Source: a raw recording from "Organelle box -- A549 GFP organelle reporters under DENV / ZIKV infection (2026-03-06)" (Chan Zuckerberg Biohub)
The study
Live human lung adenocarcinoma cells (A549), each well carrying one GFP-tagged organelle marker, were imaged in 3D every 6 h on a spinning-disk confocal in two uninfected wells, a Dengue virus well and a Zika virus well. The collection covers six markers; for this one there are 9 Zika, 9 Dengue and 17 uninfected fields.

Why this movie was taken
It is one field of the Zika well (D3), not chosen for what it shows. Left, grey: GFP-tagged VPS35, a marker for retromer / endosomes, as a maximum projection that may not span the cells' whole depth (gamma 0.7, fixed contrast, brightest parts can saturate). Right, grey: label-free phase, one plane, reconstructed from brightfield. Scale 0.353 µm per pixel. Only 4 frames, at 0, 6, 12 and 18 h after the first; filming began a few hours after virus was added (exact delay and dose not given). No channel reports which cells are infected. Cells can move, divide or detach unseen between frames. Bleaching, drift and focus are uncorrected. Fields of one well may overlap and are not independent replicates.

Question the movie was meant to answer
Do the distribution and brightness of VPS35-GFP, and the cells' shape and number, change over 18 h in a Zika-exposed well, and does any change differ from uninfected or Dengue wells?

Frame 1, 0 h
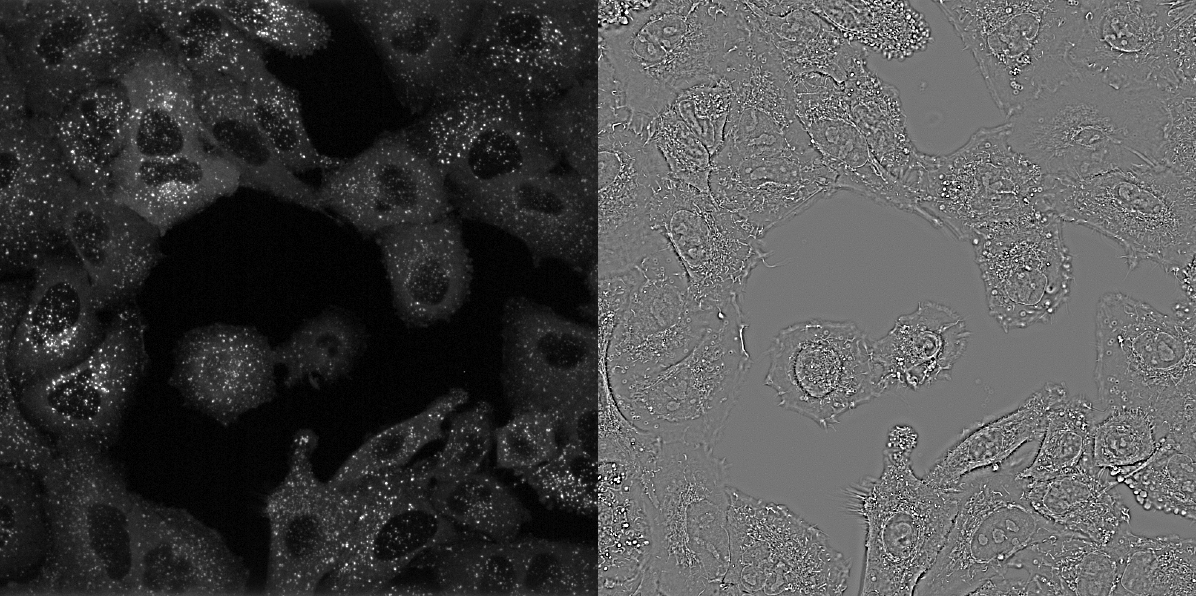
These A549 lung epithelial cells sort membrane proteins with retromer, a VPS26-VPS35-VPS29 complex. From other work, retromer cycles between the cytosol and endosomes, where Rab7 and sorting nexins such as SNX3 recruit it to pull receptors away from lysosomal degradation and return them to the Golgi or plasma membrane. VPS35-GFP should therefore report both pools, and it does: bright puncta, the retromer-coated endosomes, stand on a cytosolic haze that is largely excluded from nuclei. Puncta over nuclei are probably endosomes above or below them, merged by the projection.

Zika enters by endocytosis, fuses from acidified endosomes and then replicates on ER membranes. The experiment asks whether infection redistributes retromer or damages cells over 18 h.

At this point the endosomal system looks intact. Most cells scatter their puncta through the cytoplasm, while a few gather them beside the nucleus, where microtubule-based transport typically concentrates later endosomes. Haze and puncta brightness vary between neighbours, probably through expression level or cell thickness. Most cells are flat and attached in a patchy sheet, with two small cells touching in its largest gap. I see no widespread rounding or vacuolation, but virus was added hours ago, so this is not a pre-infection baseline, and no infected cell can be identified.

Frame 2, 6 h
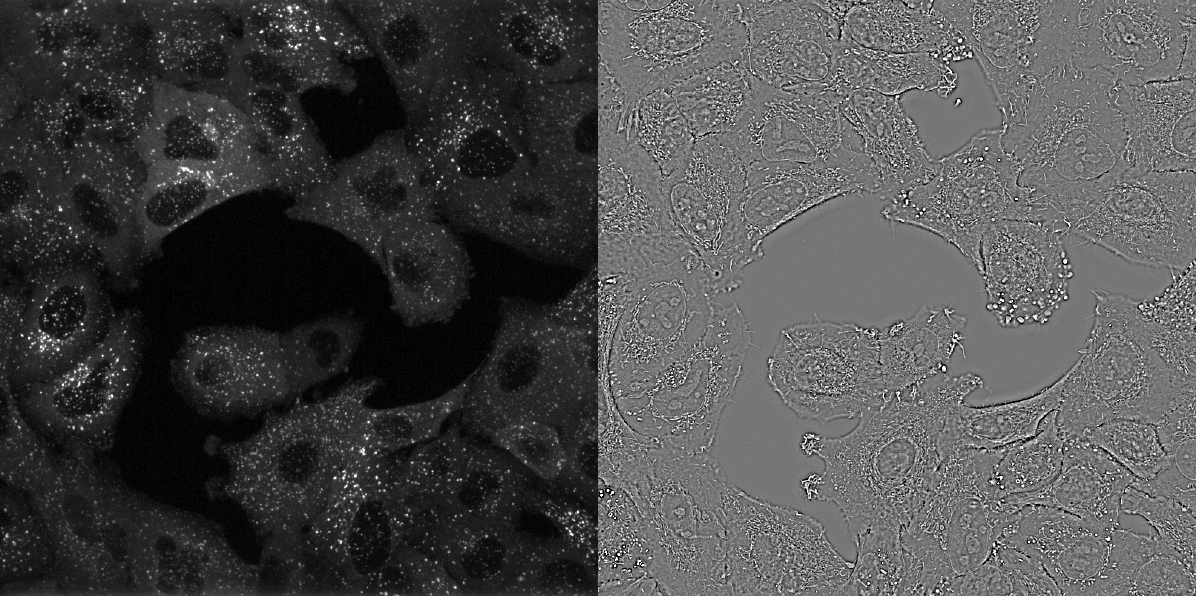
The sheet is spreading into free space while its retromer system stays largely unchanged. Cells below the gap have pushed broad, flat lamellae toward the isolated pair, and the pair itself has flattened into closer contact. The opening near the top has also narrowed, to about half its area, and cell-free space falls from about 24% to 17% of the field. Actin-driven protrusion and migration probably account for this, though division between frames could contribute.

In the larger cell of the pair, the nucleus now stands out as a VPS35-poor area with puncta around it, probably because the cell thinned and fewer endosomes lie over the nucleus. In the bright pair bordering the gap, each nucleus earlier had a cluster of puncta on its outer side. Now the gap-side nucleus lies at the free edge and its puncta face the other nucleus. Either the endosomes followed a repositioned microtubule-organising centre or the nucleus slid past them; the centre is unlabelled.

Elsewhere VPS35 remains in discrete puncta over a cytosolic haze, at the same density per area of cell as before, so I see no general loss of retromer from endosomes. A few edges carry rounded blebs, as some did before, without widespread rounding or vacuolation. None of this identifies a Zika effect.

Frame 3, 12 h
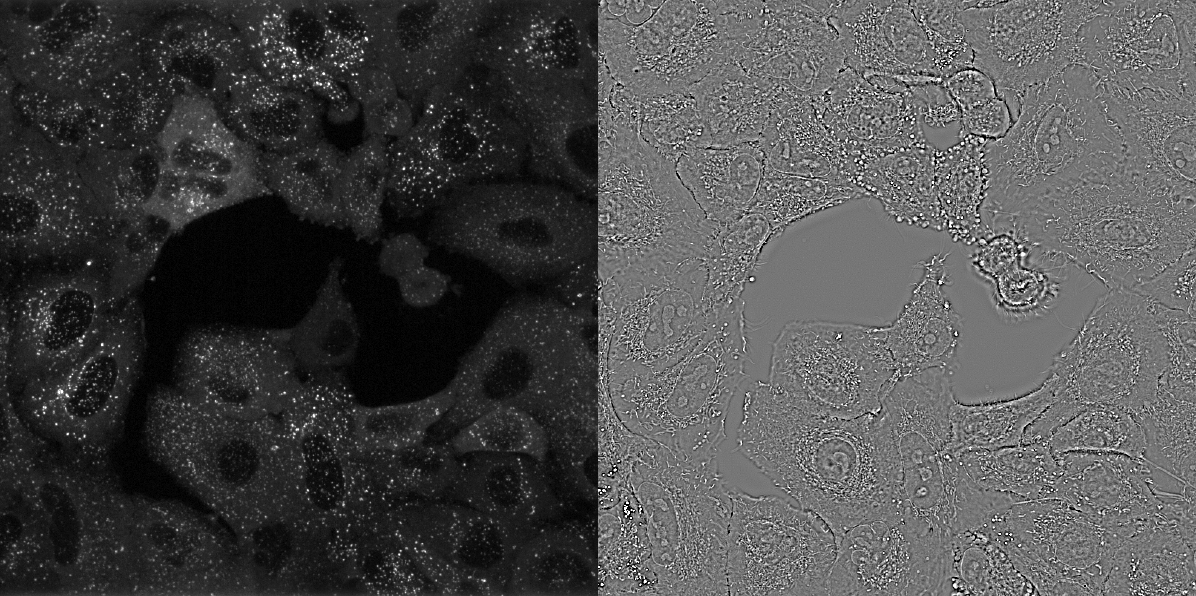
The sheet keeps closing its gap while two pairs of rounded cells appear, so adhesion and probably cell division are changing more than retromer. The isolated pair has joined the cells below: the larger cell now abuts a neighbour whose lamella has spread along the gap, and the smaller one has sent a tapering protrusion into open space, as migrating cells do.

Near where a flat, bleb-edged cell bordered the gap at 6 h, two small rounded cells now touch, each about 16 µm across. They may be its daughters after mitosis. Their origin is not certain, because the broad cell that adjoined it is also gone and two narrower cells with densely blebbed edges lie just above. Those could be that cell's own daughters, or the two 6 h cells displaced. Detachment or early death could also round cells, and the pair's ruffled outline keeps that open. A smoother pair beside the upper opening looks more like recent division. No division was seen directly.

In the bright pair, the gap-side cell's main cluster of puncta again lies between its nucleus and the gap, so the arrangement seen at 6 h was temporary.

Both rounded gap cells keep some VPS35 puncta over a cytosolic haze, though more sparsely than the flat cells, and most flat cells still carry discrete endosomes, so retromer recruitment persists. The smaller migrating cell has few puncta, but it was already dim at 6 h. No Zika effect can be assigned.

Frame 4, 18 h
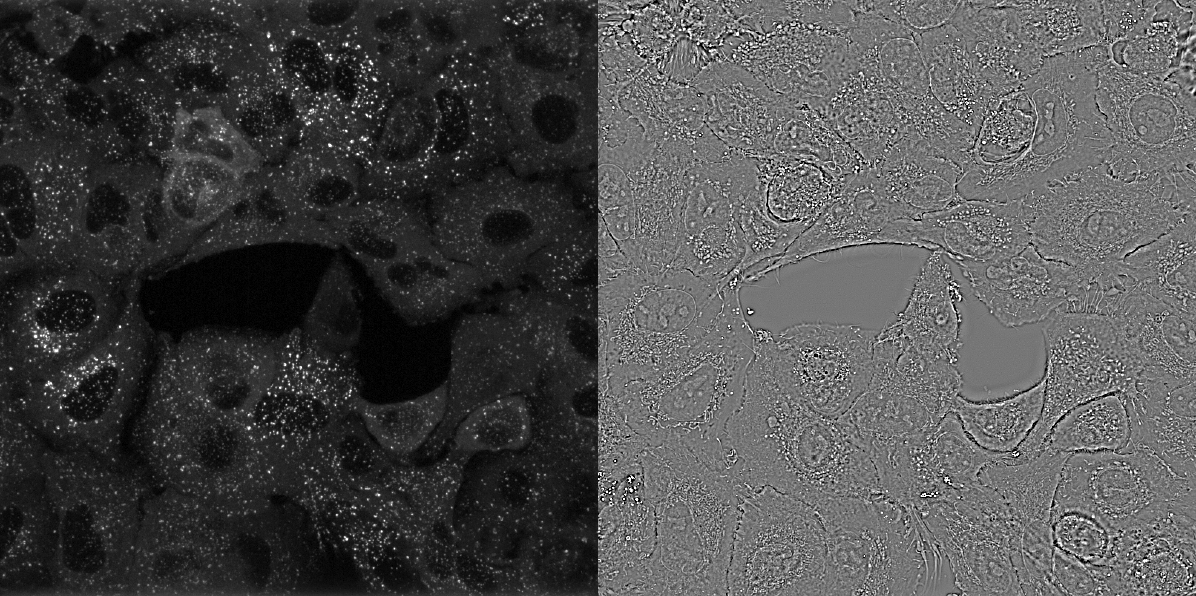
The sheet has closed about three quarters of its original gap, and its cells still load VPS35 onto endosomes. The tapering cell now reaches the opposite margin, splitting the gap in two, while flat cells have spread along the upper edge and the smaller upper opening has closed.

Where the ruffled pair sat, spread cells with separate nuclei and discrete VPS35 puncta now border the gap. The pair probably reattached, as daughters after mitosis would, which weakens the early-death reading, although detachment and replacement by neighbours remain possible. At the smoother pair's position there is no longer a rounded doublet but one compact, smooth-outlined cell pressed against a flat neighbour. It may be one of that pair that has not spread, or another cell.

The bright pair no longer borders the gap: it is now two compact cells, one with a smooth, rounded outline, and spread cells lie between them and the margin. Another compact, smooth-outlined cell lies low in the sheet. Crowding, approaching mitosis or early damage could explain these shapes; phase alone cannot decide.

At one corner of the field the sheet does the opposite. Cells that were continuous at 12 h have drawn apart around a small opening crossed by parallel fibres, probably retraction fibres or a very thin lamella left by a contracting cell. Local contraction, detachment or mitotic rounding could do this.

Retromer puncta persist in most cells, with no general shift to the cytosolic haze, widespread vacuolation or obvious widespread cell loss. Infection may be absent, early or without effect on VPS35 here, and this field alone cannot separate these.

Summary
Retromer, which contains VPS35, cycles between cytosol and endosomes, where it retrieves receptors from lysosomal degradation (known from other work). Throughout, VPS35-GFP marks both pools as discrete puncta over a haze largely excluded from nuclei.

The clearer change is in the sheet. At 0 h the A549 cells border a large gap holding an isolated pair. By 6 h cells below have spread toward that pair, probably by actin-driven protrusion, and by 12 h they have joined it. The smaller cell of the pair then extends a tapering protrusion, which by 18 h reaches the opposite margin and splits the gap. The smaller upper opening narrows and then closes. Cell-free space falls from about 24% to 6% of the field, although at 18 h the sheet parts locally at one corner.

At 12 h two pairs of rounded cells probably reflect recent division, though which cells gave rise to the pair in the gap is uncertain. By 18 h spread cells occupy the gap pair's place, so its death is less likely, though replacement by neighbours remains possible. One compact, smooth-outlined cell lies where the other pair was. It and a few similar cells are unexplained. Most cells keep their retromer puncta throughout.

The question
Partly. VPS35-GFP shows no sheet-wide loss of puncta, shift to the cytosol or brightness change: puncta stay near 90 per 1000 µm² of cell and hold about a quarter of the signal in all four frames. Cell shape does change: cells spread (6 to 18 h), round transiently (12 h) and in a few places become compact (18 h). Cell number shows no obvious loss, but movement and division prevent a reliable count.

This field does not stand apart from the few others compared. Two uninfected and two Dengue fields gave 81 to 102 puncta per 1000 µm², with a similar share of signal in puncta. Those that began with large gaps also filled in, and rounded pairs appeared in an uninfected and a Dengue field too. So neither gap closure nor rounded pairs can be called a Zika effect. These are single fields from one or two wells per condition, too few to exclude a small difference.

With no infection marker, a missing effect could mean few infected cells, too early a stage or genuine insensitivity. An unharmed sheet does not show absence of infection: in other work Zika-induced apoptosis in A549 cells was moderate and late, seen from 48 h (PMC6912272), and low-dose infection left wild-type A549 confluence unchanged over six days (PMC7349056). Changes confined to a few cells, or hidden by bleaching, focus or the partial-depth projection, could also be missed.

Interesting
1. Two neighbouring cells left of the gap keep bright puncta near their nuclei in all four frames. They may be sisters sharing a stable endosome-positioning state, or simply express more VPS35-GFP. The persistence is fairly certain, the cause is not. Lineage tracking with Rab7 and centrosome markers would test this.

2. The brightest pair has a cytosolic haze two to three times the sheet's typical level. Its gap-side cell's puncta lie between nucleus and gap at 0 h, between the two nuclei at 6 h and back toward the gap at 12 h. VPS35-GFP may exceed its VPS26/VPS29 partners or membrane sites, although thickness could raise the haze; the nucleus may move past a fixed endosome cluster, or the cluster may follow the centrosome. The reversal is clear, the causes are not. Volume-corrected intensity, endogenous-level tagging and a centrosome marker would separate these.

3. Parts of the gap margin form smooth concave arcs, clearest along the upper edge at 18 h, while the tapering cell appears to crawl. Closure may combine contractile actin cables with protrusion; in other epithelia, concave edges close by purse string and convex edges by lamellipodial crawling (PMC12527913). The shapes are clear, the mechanism here is a guess. Imaging actin and myosin, with ROCK or Arp2/3 inhibition, would test it.

